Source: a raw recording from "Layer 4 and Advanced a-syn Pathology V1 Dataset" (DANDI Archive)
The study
Alpha-synuclein preformed fibrils, which seed Lewy-like aggregates, were injected into mouse primary visual cortex (V1), and neuronal calcium was imaged there in vivo months later. One set covers layer 4 (Scnn1a-Cre:GCaMP8s mice, 3-6 months), the other a late stage (Thy1-jRGECO1a mice, 11-13 months).

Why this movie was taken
It is one of many runs, visual stimulation or spontaneous, collected to follow activity; it was not chosen for what it shows. Live Thy1-jRGECO1a mouse 1159, 13 months after injection; fibrils or control is not stated. The run is labelled DG, read as drifting gratings; stimulus times are not stored. Two-photon imaging of jRGECO1a, a red calcium indicator in excitatory neurons, brighter when they fire; it does not label aggregates. Left: fluorescence. Right: rise above each pixel's 30th percentile, black 0% to white +23%; fine speckle is noise, embossed edges are tissue motion. The 59.6 s excerpt has 150 frames, 0.4 s apart, each averaging 4 raw frames (10 Hz), rigidly aligned and smoothed in time and space, so brief events are blurred. No bleaching correction; scale not recorded.

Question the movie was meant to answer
Does fluorescence change during the run, in which cells or regions and when, and can any change be told from noise, motion or drift?

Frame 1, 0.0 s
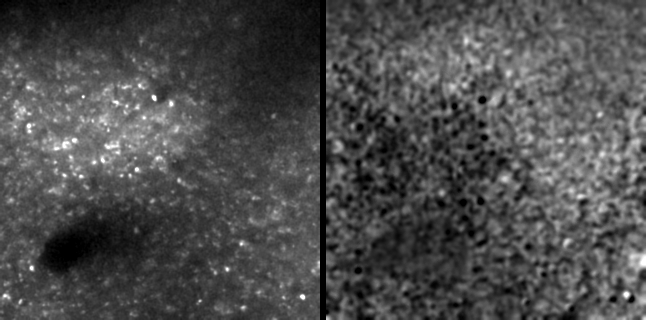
These are excitatory neurons of mouse visual cortex, with their cell bodies and a dense mesh of dendrites and axons (neuropil), expressing jRGECO1a. When a neuron fires, calcium enters through voltage-gated channels and binds the indicator, which brightens quickly and fades over a fraction of a second or longer. In healthy V1, drifting gratings drive cells tuned to their orientation and direction. The run can probe whether such activity persists 13 months after injection, but neither the aggregates nor the treatment can be seen here.

The indicator signal is strongest in a patch of neuropil studded with bright spots. Some are probably somata. Others could be indicator trapped in lysosomes, which other work found in Thy1-jRGECO1a mice [PMC6181368], or age-related lipofuscin, neither of which would follow firing closely. The dark oval below is probably a blood vessel or its shadow.

At this moment no cell can be called active with confidence. The whole field sits above its baseline, but unequally: the bright patch by about 6%, the tissue beside and above it by about 12-14%. That could be diffuse neuropil activity, a slight focus difference or fluorescence not yet bleached. Several bright spots appear as black discs, suggesting that they have moved slightly out of place or focus. The strong rise at the lower lateral edge of the field is a candidate, but edge motion could also produce it; its time course will help decide.

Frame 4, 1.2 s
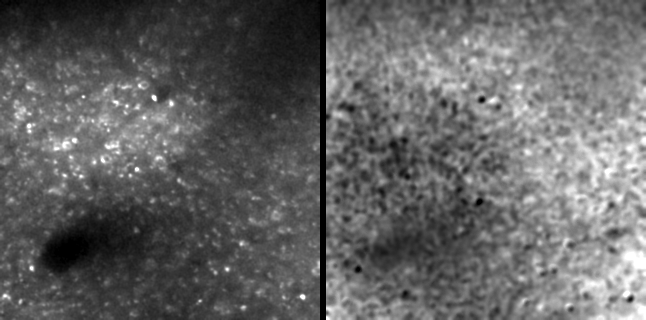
The neuropil beside the bright patch, and to a lesser degree the tissue above it and the patch itself, gains fluorescence together over about a second. Its signal climbs fastest between 0.4 and 0.8 s, then rises more slowly. Bleaching would only dim the indicator, so it cannot explain this climb, although it could still contribute to the high starting level. One reading is that many dendrites and axons are taking up calcium at once, as happens when a local population fires or receives shared input. No individual soma clearly lights up, and a link to a grating cannot be tested.

A focus shift remains an alternative, though a weaker one than the embossing suggests. Paired bright and dark edges persist around some spots because the tissue sits slightly away from its usual position, but it moves little during the climb itself, and the spots of the patch keep nearly the same contrast. The strong rise at the lower lateral edge persists and spreads inward, making a single-frame artefact less likely, but it does not yet distinguish activity from displacement. A later fall without matching edge changes would favour calcium.

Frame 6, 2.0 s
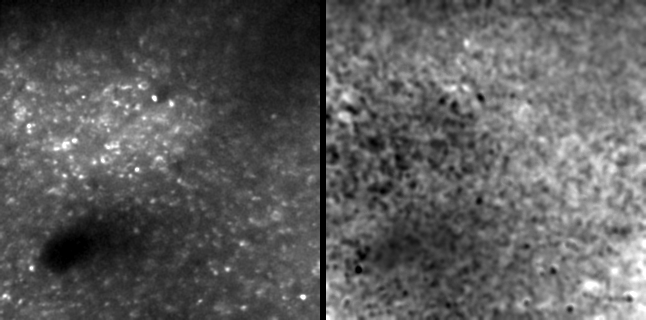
The neuropil beside and above the bright patch loses part of its raised signal. It holds near its peak until 1.6 s, with the lower lateral edge still strengthening, then falls broadly by 2.0 s while that edge shrinks to a smaller strip. A rise and partial fall within about two seconds fits a shared calcium transient: firing subsides, calcium is pumped out and jRGECO1a releases it. Bleaching alone would not produce a rise followed by a fall.

The fall does not settle the matter, because tissue position changes too. Paired edges around several lower spots weaken, while new bright and dark pairs appear at the upper border of the patch. A small return in focus could therefore dim the whole region.

At the patch's outer side, a small cluster of spots brightens by 1.6 s and stays raised at 2.0 s while the surrounding neuropil remains low. These are the first candidates for active somata, but dark neighbours leave displacement possible.

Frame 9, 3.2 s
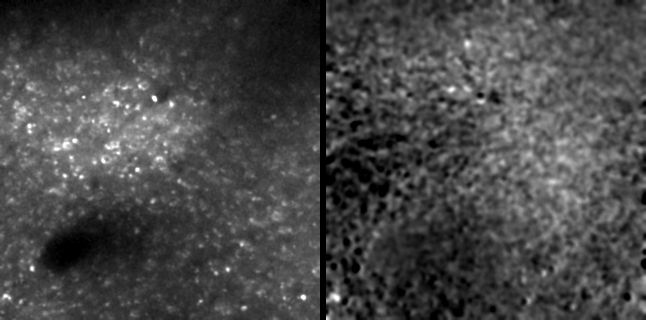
The tissue shifts as the neuropil signal continues to fall, which weakens the case for a purely neural transient. The strong rise at the lower lateral edge mostly collapses between 2.0 and 2.4 s, just as black discs appear along that edge, then fades more slowly. By 2.8 s similar discs also crowd the opposite side of the field. Many neurons are unlikely to fall below baseline together at both margins, so the bright structures there have probably moved sideways or in depth.

The neuropil beside the bright patch dims less and keeps a modest, diffuse rise at 3.2 s. Calcium clearance after a single burst would probably have removed more of it, so this remainder suggests continued low-level activity, fluorescence not yet bleached or a focus offset.

The spot cluster I proposed as active somata loses its rise by 2.4 s amid spreading dark discs. Sideways displacement does not account for all of that rise, but other spots change by as much through motion at this time, so brief firing and displacement remain equally open. One spot above the patch stays raised throughout, but a constant signal does not show firing.

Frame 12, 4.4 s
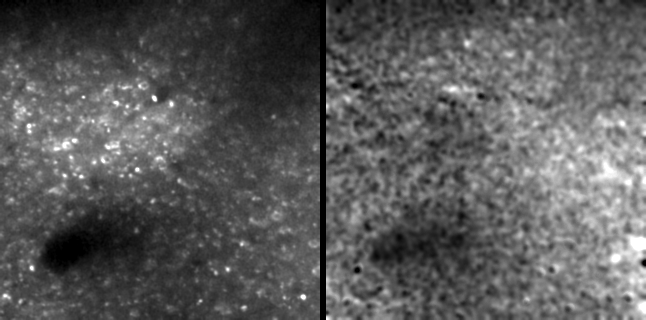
The neuropil beside the bright patch probably takes up calcium again, with a second rise in the region that brightened in the first seconds. It gains a little by 4.0 s and then jumps by 4.4 s, most strongly toward the lateral edge. Such a rapid, regional gain fits many dendrites and axons being driven together better than bleaching or slow drift. The presumed vessel, which should contain little or no indicator, does not rise with it, which argues against a field-wide change in laser power.

Near the lower lateral edge, a compact round spot appears between 4.0 and 4.4 s with no dark partner. It is the best candidate yet for a soma starting to fire, although a shift in depth could mimic it. The larger bright spot at the margin is less convincing, because a black disc sits beside it.

Motion is not excluded: the black discs on the opposite side largely fade over this interval, so tissue there is probably returning toward its usual position as the neuropil brightens.

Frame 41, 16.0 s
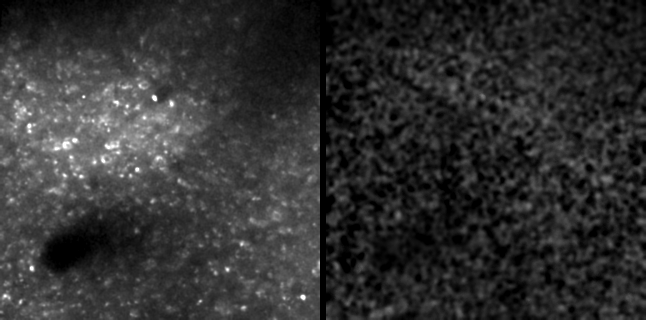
The neuropil goes through several shared rises before settling close to its baseline at 16.0 s, so the population was active well after 4.4 s. The raised signal lasts to about 6 s with a second peak at 5.6-6.0 s, falls by 8.0 s, and rises again across most of the field to a peak at 9.2 s, about 6% above its surroundings in time beside the bright patch toward the lateral edge. Tissue motion overlaps these: the lower field is displaced at 5.2-5.6 s, and the whole field jumps sideways as the 9.2 s rise ends, with embossed edges at 10.0 s. Calcium uptake by many dendrites and axons fits the rises, but depth shifts are not excluded.

A further rise peaks at 14.8 s and is gone by 15.6 s. It is brief but reaches most of the field, again strongest laterally, while the tissue stays still and the bright spots keep their contrast. A shared calcium transient therefore explains it better than motion, and bleaching cannot cause it. By 16.0 s few paired edges remain.

The round soma candidate near the lower lateral edge fades within about a second of appearing, during the motion, so firing and displacement both remain possible. A compact spot in the lateral neuropil is raised from 12.8 to 13.6 s and gone by 14.4 s, a weak new candidate. The flare at the margin at 13.6 s also vanishes by 14.4 s; the tissue barely moves then, so a process firing at the edge is possible, although part of it lies out of view.

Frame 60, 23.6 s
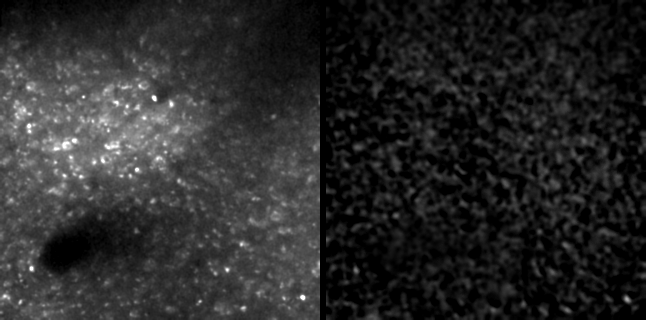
The neuropil goes through its cleanest rise and fall so far, probably a shared calcium transient. After a weaker rise at 16.4-16.8 s, mainly at the lower lateral margin, it is near baseline at 19.2 s, gains signal across most of the field by 19.6 s, peaks at 20.0 s at about 8% beside the bright patch toward the lateral edge, stays raised until 21.2 s, and is back near baseline by 22.0 s. This fits many dendrites and axons being driven together, then clearing calcium as firing subsides. The bright patch rises about half as much in proportion and the presumed vessel less still. The tissue hardly moves and the patch's spots keep their contrast, so neither displacement, a depth shift nor brighter laser light explains the rise well; a blood-volume change could contribute. The steady spots fit indicator stored in lysosomes better than firing. The trigger, grating or spontaneous, is unknown.

A compact site at the outer side of the bright patch brightens from 20.8 s, peaks at 21.2 s at nearly 20% above its surroundings and is mostly gone by 22.0 s, with no dark partner and almost no movement. It is the strongest candidate yet for a firing soma or process, and it lies in the cluster that rose at 1.6-2.0 s. A flare at the opposite, lateral margin at 20.8 s lies too close to the edge to judge. By 23.6 s the population is quiet again, with faint streaks near the lower edge suggesting slight displacement.

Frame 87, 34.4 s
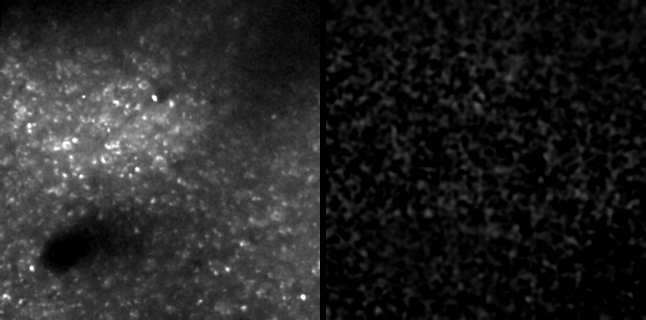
The neuropil goes through at least three shared rises and falls, so the event near 20 s was not isolated. The largest starts at 24.8 s, peaks at 25.2 s across most of the field, at about 10% toward the lateral edge, and is gone by 26.4 s. Further rises peak at 30.0 s, back near baseline by 30.8 s, and at 32.8 s, after a weak lateral rise at 31.6 s, with a sharp drop between 33.2 and 34.0 s. This fits dendrites and axons being driven together in bursts, with calcium cleared between them. Slow bleaching cannot produce the repeats, and the presumed vessel rises much less than its surroundings. The 25.2 s rise coincides with a small step in tissue position, but that step lasts beyond 26.4 s while the signal returns, and the spots keep their contrast. Around 30.0 and 32.8 s the tissue barely moves. The spacing alone cannot link these bursts to gratings.

A compact site in the lower lateral neuropil brightens with the 25.2 s rise, stays about 15% above its surroundings to 26.0 s as the neuropil around it falls, and fades by about 27 s with no dark partner. It probably reports a soma or process that fires longer than the population around it. Another spot raised from 30.0 s gains a dark neighbour and stays unconvincing.

At 34.0 to 34.4 s the lower lateral neuropil is dim again, perhaps from low firing, bleaching or more light absorbed by increased blood volume.

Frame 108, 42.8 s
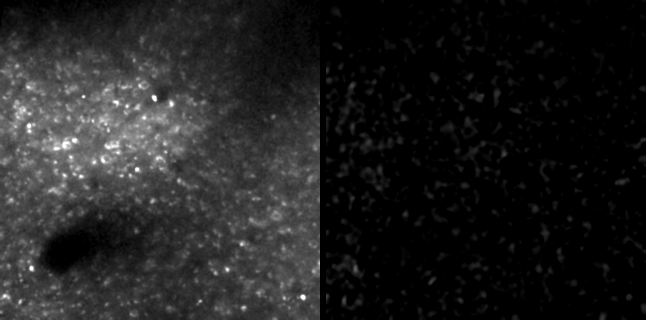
The neuropil goes through at least three more shared rises and falls, then becomes quieter than at 34.4 s. It peaks at 35.6 s, weakly again at the lower margins at 36.8 s, then at 38.4 s, mostly toward the lateral edge, and at 40.4 s, returning near baseline by 41.2 s. The presumed vessel again rises less, the tissue moves little and the patch's spots hold nearly steady, so bursts of shared input remain the better reading. Most of the signal goes within 0.4-0.8 s, which suits this indicator: in Thy1-jRGECO1a mice somatic signals halve in about 0.11-0.18 s after a visual response [PMC6181368]. A small depth shift or blood-volume change could still contribute.

A compact spot at the opposite margin strengthens from 38.4 to 38.8 s, nearly 20% above its surroundings, and is gone by 39.6 s without a dark partner while the tissue stays still. It is probably a soma or process firing briefly. A fainter spot below the vessel rises with the neuropil in both the 38.4 and 40.4 s episodes, most strongly in the second, as a neuron sharing the population drive might. The cluster at the outer side of the bright patch brightens weakly again at 36.8-37.2 s.

By 42.8 s little exceeds baseline, consistent with low firing plus some bleaching.

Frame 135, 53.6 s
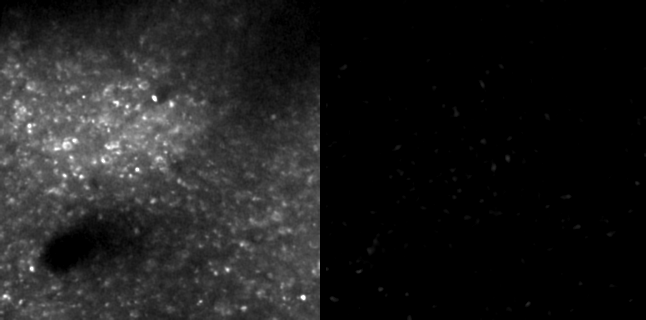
The neuropil ends this interval in one of its quietest states, after one clear shared rise and two weaker, less certain ones. The clear rise starts at 44.8 s, peaks at 45.2 s across most of the field, at about 7-9% toward the lateral and lower lateral margins, and is back near baseline by 46.0 s. The tissue barely moves and the patch's spots keep their contrast, so many dendrites and axons taking up calcium together and clearing it is the best reading, and bleaching is excluded by the rise. It is not much weaker than the bursts near 30 s once the falling baseline is allowed for.

A local rise at the lower lateral margin at 48.8-49.2 s is mostly lost by 49.6 s and could be a smaller burst. A faint, patchy rise from 51.2 to 52.4 s is gone by 53.2 s, but it ends with a real shift: streaks spread across the field and the bright spots lose about 5% of their contrast, so the tissue has moved in depth and this rise cannot be credited to calcium.

By 53.6 s almost no tissue exceeds baseline and raw fluorescence is slightly lower than at 42.8 s, including in the bright patch. The spots are still blurred, so the depth shift probably adds to low firing and bleaching here. No soma shows a convincing transient.

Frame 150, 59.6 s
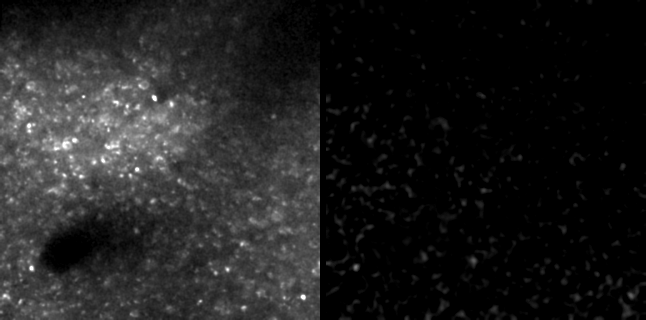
The neuropil stays mostly quiet, with one weak, local rise. Its signal increases at the lower lateral margin at 56.4 s, spreads slightly inward by 56.8 s and is gone by 57.6 s. A small group of dendrites and axons taking up calcium and clearing it would fit, and bleaching alone would not. However, fainter signal at the opposite margin keeps a depth shift possible, because the tissue is still returning from its displacement near 52 s. The faint speckle elsewhere, including the slight increase at 59.6 s, is too close to noise to call activity. One bright spot beside the vessel is faintly raised at 55.2 to 55.6 s and again at 59.6 s, but tiny displacements could do the same.

Across the run, the repeated regional rises, clearest near 20, 25 and 45 s, probably report shared population activity. Three compact sites, at 21.2, 25.6-26.0 and 38.8 s, brightened enough without matching motion to count as probable single cells or processes firing. The later bursts are not much weaker than they look against a fixed baseline suggests, because that baseline takes no account of the slow dimming. The lower lateral rise at 56.4-56.8 s is one of several that fall near a 4 s grid through the run, which could reflect regular gratings, but without stimulus times this run alone cannot prove it. Pathology cannot be credited.

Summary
Excitatory neurons in visual cortex take up calcium when they fire, and jRGECO1a in their somata, dendrites and axons brightens, then dims as calcium is cleared. The neuropil rose and fell repeatedly across most of the field, most strongly toward the lateral edge, probably because many processes were driven together. Early rises at about 1-2, 4.4-6 and 9.2 s overlapped tissue motion. Later ones were cleaner: 14.8 s, 19.6-21.2 s (peak 20.0 s), 25.2 s (the largest after the first seconds, about 10% laterally), 30.0, 32.8, 35.6, 38.4, 40.4 and 45.2 s. Only weak, local or motion-linked rises remained at 49-57 s. Three compact sites brightened by about 15-20%, at 21.2, 25.6-26.0 and 38.8 s, and are probably single somata or processes firing. Beneath these events the signal fell by about 8% in the bright patch and 14% in the lateral neuropil, probably mainly through bleaching. Allowing for that, the 45.2 s burst was about as strong as those near 30 s.

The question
The movie answers this largely. Fluorescence does change, mainly in neuropil toward the lateral edge. During the clean events the diffuse signal gained about 2-8% while the bright spots kept nearly the same contrast and the tissue moved little. That argues against motion, a depth shift or a change in laser power; when focus did shift, near 52.4 s, the spots lost about 5% of their contrast. Stray screen light should add equally everywhere, but the presumed vessel gained far less than its surroundings. Blood-volume changes remain possible, although in V1 neurons expressing GFP without a calcium sensor the mean rise at running onset was only about 1%, and gratings lowered the signal [PMC12119086]. Changes at 0-10 s are confounded by motion, and the rise at 51-52.4 s by a depth shift. The slow decline is bleaching or drift. Single-cell activity is resolved only in a few candidates; tuning and pathology are not.

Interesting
First, the rises probably follow a clock of about 4 s: peaks near 4.8, 9.2, 13.2, 16.8, 20-21, 25.2, 28.8, 32.8, 36.8, 40.4, 45.2, 49 and 56.8 s fall close to that grid, some weakly, with extras at 14.8, 30.0, 35.6 and 38.4 s. This movie alone cannot separate 4 from 5 s. But a second grating-labelled run from the same mouse, matched by time since recording began, rises and falls with it (correlation 0.45, more than at any other lag), and such runs from two other mice, one weak, peak within about 0.6 s of the same phase. Two spontaneous runs show no significant 4 s rhythm. Locking to regular gratings is the likeliest cause, though the period was chosen from these data; stimulus, running and pupil records would settle it.

Second, slow trends differ by region and structure. Lateral and upper tissue dims most, the bright patch less, and the bright spots hardly at all. Other work found jRGECO1a bleaching low in somata but significant in thin axons [PMC4846379], which could explain this; tilt or a real fall in neuropil calcium could add to it. Reference z-stacks could help.

Third, some bright structures are rings, as expected for somata with nucleus-excluded indicator, while others are filled and steady through the bursts. The latter are perhaps lysosomes, where jRGECO1a is known to accumulate [PMC6181368], or lipofuscin. This is tentative; spectral imaging and LAMP1 staining, with phospho-synuclein staining, could test it.

